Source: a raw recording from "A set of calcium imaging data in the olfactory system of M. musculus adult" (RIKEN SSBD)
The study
In vivo two-photon GCaMP imaging of the adult mouse olfactory system, from sensory neurons to mitral/tufted (M/T) cells, comparing activity during nasal airflow (natural breathing, artificial sniffing or continuous flow) and during odors at several dilutions.

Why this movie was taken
It is one of a series pairing benzaldehyde or valeraldehyde with periodic or continuous airflow. Here M/T cells (dendrites in glomeruli, inferred) are filmed with valeraldehyde 1:100 and periodic airflow, one artificial sniff per 0.6 s; these conditions are inferred from labels and, for the sniff period, signals. Odor onset, about 54 s, is inferred from sampled trials of the series, not recorded; the odor's end is not given. Both panels show the same 509 x 24 µm strip. Top: GCaMP fluorescence (variant unknown), lightly smoothed. Bottom: dF/F against the 47-52 s mean, blurred by 4 µm: black no change, red +30%, yellow +80%, white +150% or more, blue -25%, cyan -50%. There are 207 frames, 0.106 s apart, each the mean of 3 scans, from 47.0 to 68.8 s of a 76 s recording. No motion or bleaching correction; detector offset not subtracted. The trial was not chosen for its content and may be uneventful.

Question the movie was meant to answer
Does M/T calcium signal change with periodic airflow and around the inferred odor time, and if so, when, where along the strip and in which direction?

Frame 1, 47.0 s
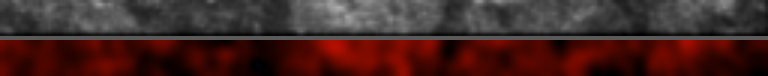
The strip probably crosses several glomeruli of the olfactory bulb, where mitral and tufted (M/T) cells spread their apical dendrites to receive glutamate from sensory axons. Each glomerulus collects axons from sensory neurons carrying one receptor type, so neighbours can be tuned to different odors, while periglomerular and short-axon cells inhibit locally and between glomeruli. GCaMP reports calcium entering the dendrites through synaptic receptors and voltage-gated channels, a slow proxy for excitation. In other work, many sensory neurons also respond to the mechanical force of airflow, so sniffing alone can drive M/T cells rhythmically. The experiment asks how this airflow rhythm combines with valeraldehyde, which can excite some glomeruli and suppress others.

The odor is not yet expected, and the M/T dendrites are already active above their baseline average. Calcium is raised modestly over most of the strip, by about 13% across the central patch and just over 20% in its brightest part; at roughly 100 µm wide this patch is the size of a glomerulus. The patches on either side are raised by about 10%, and the dim gaps between patches change less. Such a shared rise fits dendrites caught near the peak of a sniff-driven cycle, but tissue movement or spontaneous activity could look similar in one frame. Repetition every 0.6 s would support airflow drive.

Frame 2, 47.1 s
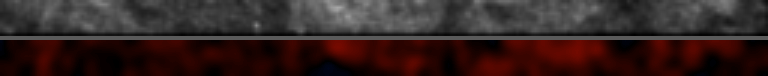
Calcium is falling in most of the M/T dendrites, as expected if the shared activation at 47.0 s is now ending. In the central glomerulus-sized patch the mean dF/F drops by more than half in 0.1 s, from about +13% to +5%, and the tissue toward the near end falls back by a similar share. Just beyond the dark gap next to the central patch, another patch largely keeps its signal at about +9%, so the decline is uneven. Neighbouring glomeruli could differ in the timing of their sensory input or local inhibition, but one interval cannot separate that from noise.

When excitation stops, pumps and exchangers clear dendritic calcium, and GCaMP lags behind as it releases its own. A fall this quick would suit a fast GCaMP variant, though a small tissue shift could contribute. The slight dip below baseline at the central patch's edge is too small and local to call suppression. Airflow drive remains unproven until the rise repeats, and odor is not yet expected.

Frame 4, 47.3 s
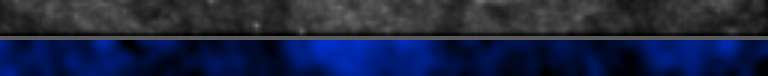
The M/T dendrites have moved into the low phase of what is probably an airflow-driven cycle, with calcium falling below the early mean along almost the whole strip. The central glomerulus-sized patch changes most, from about +5% to -13% in 0.2 s, and close to -20% at its lowest point. The patch beyond the dark gap still sits near the early mean 0.1 s earlier, when the near-end, central and far tissue is already below it, and ends less far down, so glomeruli seem to differ in the size and perhaps the timing of their drive.

Negative dF/F here need not mean odor suppression or active inhibition: the baseline averages peaks and troughs together, so a strongly modulated glomerulus must dip below it between sniffs. Waning sensory input, perhaps sharpened by local inhibition, would be enough. A small bright spot stays in place with little dimming, which argues against a sideways shift, although a change in focal depth remains possible. A rebound near 47.6 s would support sniff locking.

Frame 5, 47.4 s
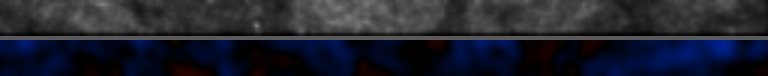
The M/T dendrites of the central glomerulus-sized patch are starting to recover from their trough, as expected if the next sniff is delivering fresh sensory input. Their signal climbs from about -13% to -2% in 0.1 s, and the near-end tissue, the stretch toward the small bright spot and the patch beyond the dark gap return close to baseline with it. Glutamate from sensory axons probably depolarizes the dendrites again and lets calcium in faster than pumps remove it.

The far glomerular patch lags this recovery, rising only from about -10% to -7%, and the small patch beside the dark gap barely moves from about -5%. A delay shorter than one 0.1 s sample, a weaker early drive or noise would each be enough to explain so small a difference, so it does not yet show that glomeruli follow the rhythm at different phases. An uneven change in focus could also mimic it. A return to a peak near 47.6 s remains the key test of airflow locking.

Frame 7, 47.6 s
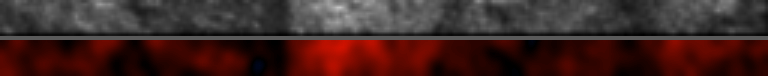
The M/T dendrites have entered a second shared activation, about 0.6 s after the one at 47.0 s, as expected if each artificial sniff excites the sensory axons before any odor arrives. Calcium rises above the early mean along most of the strip within 0.1 s. The central glomerulus then climbs further to about +15%, and about +25% in its brightest part, while its neighbours gain less, so it again appears to receive the strongest drive or be least restrained by local inhibition. The far patch follows closely, reaching about +10%.

The far patch, still low at 47.4 s, is up by the next sample, so any lag between glomeruli in this cycle is about 0.1 s or less.

The dark gap beside the central patch barely changes, which argues against a uniform brightness artifact. However, the small bright spot dims as the dendrites brighten, so a slight focal shift may contribute. One repeat supports airflow locking but does not prove it, especially as the sniff period was itself inferred from such signals.

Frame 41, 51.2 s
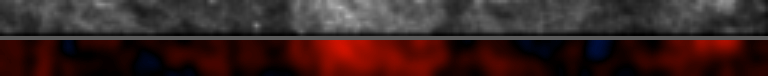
The M/T dendrites are still cycling with what is probably airflow, with no sustained change in state before the expected odor. Calcium in the central glomerulus falls to about -12% at 50.9 s and returns to about +15% by 51.2 s, matching its 47.6 s peak. That trough comes 3.6 s after the one at 47.3 s, and the cycles between them keep a 0.6 s period. Each sniff therefore seems to drive sensory input and recovery about equally, without obvious adaptation. In companion trials of the series with continuous airflow, M/T dendrites show almost no 0.6 s rhythm before odor, which favours airflow pulses as the cause here.

During this upswing the central glomerulus dominates, whereas late in the previous active phase calcium was more evenly spread along the strip. Its drive may be stronger or earlier, or its restraint by local inhibition quicker, but ordinary cycle-to-cycle variation could also explain this. The far glomerulus swings nearly as widely, and the near-end patch about half as much, all in step.

The small bright spot now persists in place through both peak and trough, so the focal shift I suspected at 47.6 s is unlikely to explain the rhythm, although pulse- or breathing-related movement could still contribute.

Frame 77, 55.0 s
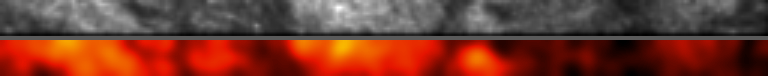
The M/T dendrites now show what is probably their response to valeraldehyde, much stronger than airflow alone produced and spread differently across glomeruli. Near the inferred odor onset, they leave an ordinary trough at 54.4-54.5 s. A near-end glomerular patch that airflow modulated only about half as strongly as the central one starts first, at 54.5 s, and averages above +100% by 54.6 s. A small patch just beyond the dark gap follows, reaching about +80% by 54.7 s. The central glomerulus is still low at 54.5 s and peaks near +70% at 54.8 s. The far glomerulus rises with it to about +33%, three times its airflow peak, while the stretch between it and the small patch stays below +10%.

This pattern suits receptor-specific input: well-tuned sensory axons probably fire earlier and harder in the sniff. The central peak keeps its airflow phase, 3.6 s after 51.2 s, so odor seems to ride on the rhythm. Airflow alone had moved the glomeruli together, but the near-end patch now leads the central and far ones by 0.1 s or slightly more, under probable odor.

By 55.0 s calcium is falling but still raised. The fixed dark gaps and bright spot argue against movement; delayed inhibition could contribute to the timing differences.

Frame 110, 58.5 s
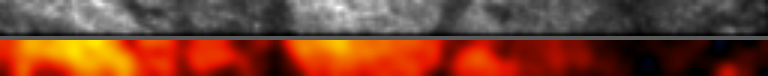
The M/T dendrites have settled into a sustained odor state, probably driven by valeraldehyde, but glomeruli reach it by different routes while the sniff rhythm runs on. The central glomerulus responds most to the second odor sniff, averaging about +110% at 55.4 s, then weakens until it peaks near +55% at 58.4 s. The far glomerulus adapts further, from +40% at 55.4 s to about +10%, with troughs near -8%, essentially its airflow range. The near-end patch hardly adapts, surging to about +110-120% on every sniff. Receptor adaptation, presynaptic inhibition of sensory axons or growing local inhibition could each weaken some glomeruli and spare others.

Calcium no longer empties fully between sniffs: the near-end patch stays near +35-40% in its trough, and the central glomerulus falls only to about +12%, against -12% before odor. Its swing, now about 45 points, remains well above the roughly 25 of airflow alone, so odor lifts both its floor and its rhythm.

The order also persists. The near-end patch leads, the small patch follows and the central glomerulus trails by about 0.1 s at each sniff, which supports a reproducible latency difference.

The adjoining stretch that barely responded at first climbs to about +33% by 55.7-56.3 s, then holds about +15-30% with little sniff modulation, suggesting slower recruitment.

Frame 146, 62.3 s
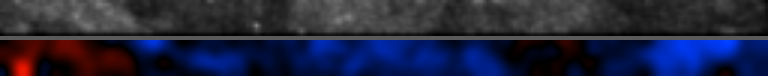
The M/T dendrites have left the raised odor state, probably because valeraldehyde has stopped. The near-end patch makes a last full surge to about +110% at 60.1 s, then misses the next and falls to about +10% by 60.7 s and to baseline by 61.0 s. Loss this abrupt, after surges that had barely weakened, favours odor removal over adaptation, although the odor's end is not recorded.

The other glomeruli recover at their own pace. The central glomerulus gives two smaller sniff-timed surges, +29% at 60.9 s and +20% at 61.4 s, before peaking at only about +8% near 62.0 s and falling to -10%. Residual odor or persistent sensory firing could sustain them. The adjoining stretch, recruited late, holds about +20-25% until 61.4 s and returns to baseline only at 62.3-62.4 s. Glutamate input that outlasts the odor in some glomeruli is known from other work (PMC8059884).

The small patch sinks to about -5 to -11%, and the far end, still peaking near +8% in the last odor sniffs, now cycles between about -16% and -8%. Both suggest after-odor suppression, with weaker sensory input or lasting inhibition as candidates. Bleaching or a focal change could contribute. A near-end spot stays at about +10-20%, still rising with each sniff, so lingering dendritic calcium is a likely reason.

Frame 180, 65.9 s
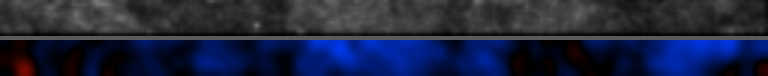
The M/T dendrites have moved further from the odor state into an airflow rhythm that is damped in some glomeruli but not in others, with troughs 0.6 s apart. The near-end glomerulus again swings by about 14 points, as it did under airflow alone before odor, and its remaining raised floor drains away, from about -3 to +10% earlier in this stretch to a trough near -4% at 65.9 s. One spot within it stays higher through most cycles. Its drive therefore looks restored, with no need for sensitization or leftover odor. It peaks at most a few hundredths of a second before the central glomerulus, both having begun to rise at 65.4 s, so the clear lead seen under odor has nearly gone.

The central glomerulus keeps its phase but climbs only from about -14% to baseline near 65.6 s. Its swing is now roughly 13-18 points, about 70% of its pre-odor size, and the small patch and adjoining stretch are reduced to about half or less. Adapted sensory axons or lingering inhibition could do this; because the near-end patch is spared, bleaching alone does not fit.

The far end, though near -14% in both troughs, regains baseline at the sniff peak, so the lasting suppression I suggested at 62.3 s has eased or was only partial.

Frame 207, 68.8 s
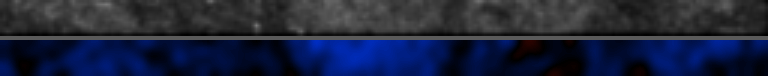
The M/T dendrites have shed the probable odor state, but not all have regained their pre-odor airflow response. The near-end glomerulus now empties to about -8% in the 68.3 s trough, its usual pre-odor low, so its raised floor is gone. It still swings by about 14 points, unchanged from before odor, and starts rising at 68.4 s together with the central glomerulus. Its airflow drive therefore looks fully recovered.

The central glomerulus climbs only from about -16% to baseline at 68.6 s, five cycles after 65.6 s. Its swing stays near 16 points, about two thirds of its pre-odor size. Its damping has not eased, which favours slowly recovering sensory axons or lasting inhibition, although a slow drop in its mean level could include some bleaching.

The far end swings from about -11% to +7% and is regaining its rhythm, larger than at 62-65 s though not quite full, so its earlier low level was not lasting suppression; uniform bleaching also fits poorly. The near-end spot I called persistent now falls to baseline in the trough, so it probably reflected lingering calcium rather than a focal change. By 68.8 s all these dendrites are heading into the next ordinary trough.

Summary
Mitral and tufted (M/T) dendrites receive glutamate from sensory axons within receptor-specific glomeruli, and GCaMP reports the resulting calcium entry. Before odor (47.0-54.4 s), the dendrites cycled together every 0.6 s, probably because each artificial sniff excited sensory neurons. The central glomerulus swung most, between about -12% and +15%, the far one nearly as much, and the near-end patch about half as much.

From about 54.5 s, probable valeraldehyde recruited the near-end glomerulus most strongly. It made ten sniff-paced surges to about +110-120%, hardly weakening, with calcium still raised in the troughs. The central glomerulus followed each surge about 0.1 s later, peaking near +113% at 55.4 s and adapting to about +50%. The far glomerulus reached +40% at 55.4 s and then returned to its airflow range, while an adjoining stretch joined slowly.

The last surge came near 60.1 s, and the near-end patch was back at baseline by about 61 s, which favours odor removal over adaptation. The central glomerulus gave two smaller surges (60.9 and 61.4 s), and the adjoining stretch stayed raised until about 62 s. The rhythm then continued, about a third smaller centrally to 68.8 s but undiminished at the near end.

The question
The movie answers this largely. M/T calcium changes with a rhythm matching the inferred sniff period (47.0-54.4 s), most strongly in the central and far glomeruli. This file has no airflow trace, but two companion trials with continuous airflow, over similar though not identical tissue, lack the rhythm before odor, so airflow pulses are its likely cause.

Around the inferred odor time the change is clear: large, sniff-paced increases from about 54.5 to 60.3 s, strongest near one end, later and adapting centrally, brief at the far end and slow in the adjoining stretch. Decreases are smaller. After odor, the far end and small patch fell below their airflow range or lost their peaks (61-64 s), and the central level drifted down; no convincing suppression appeared during odor. A repeat trial of the same strip reproduces the pattern of rises, adaptation and after-odor changes. Without a blank, odor specificity remains untested.

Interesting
1. Glomeruli that cycled together under airflow took on an order under odor: the near-end patch led the central glomerulus by about 0.1 s on every sniff, and the lead nearly vanished afterward. Early-activated glomeruli are reported to carry odor identity across concentrations (PMC12236928). I am confident of the order, which the repeat trial shares, and less of its cause; faster imaging across concentrations, with sensory axons recorded too, would test it.

2. Past odor changed airflow drive unevenly. The near-end patch, driven hardest, kept its pre-odor swing of about 14 points, while the central glomerulus dropped from about 24 to 16 without recovering by 68.8 s. Sensory adaptation or lasting inhibition could explain this; uniform bleaching does not. My confidence is moderate to high for the difference, low for the cause. Blank trials, longer recordings and local GABA blockade would help.

3. Neighbouring glomeruli answered one odor with steady, adapting, brief or slow, outlasting responses. Similar diversity exists in the glutamate input to M/T cells (PMC8059884), so it may arise before the dendrites, though lateral excitation or different M/T cell types are possible. The time courses repeat, so my confidence in them is high; simultaneous glutamate and calcium imaging across dilutions would locate their origin.

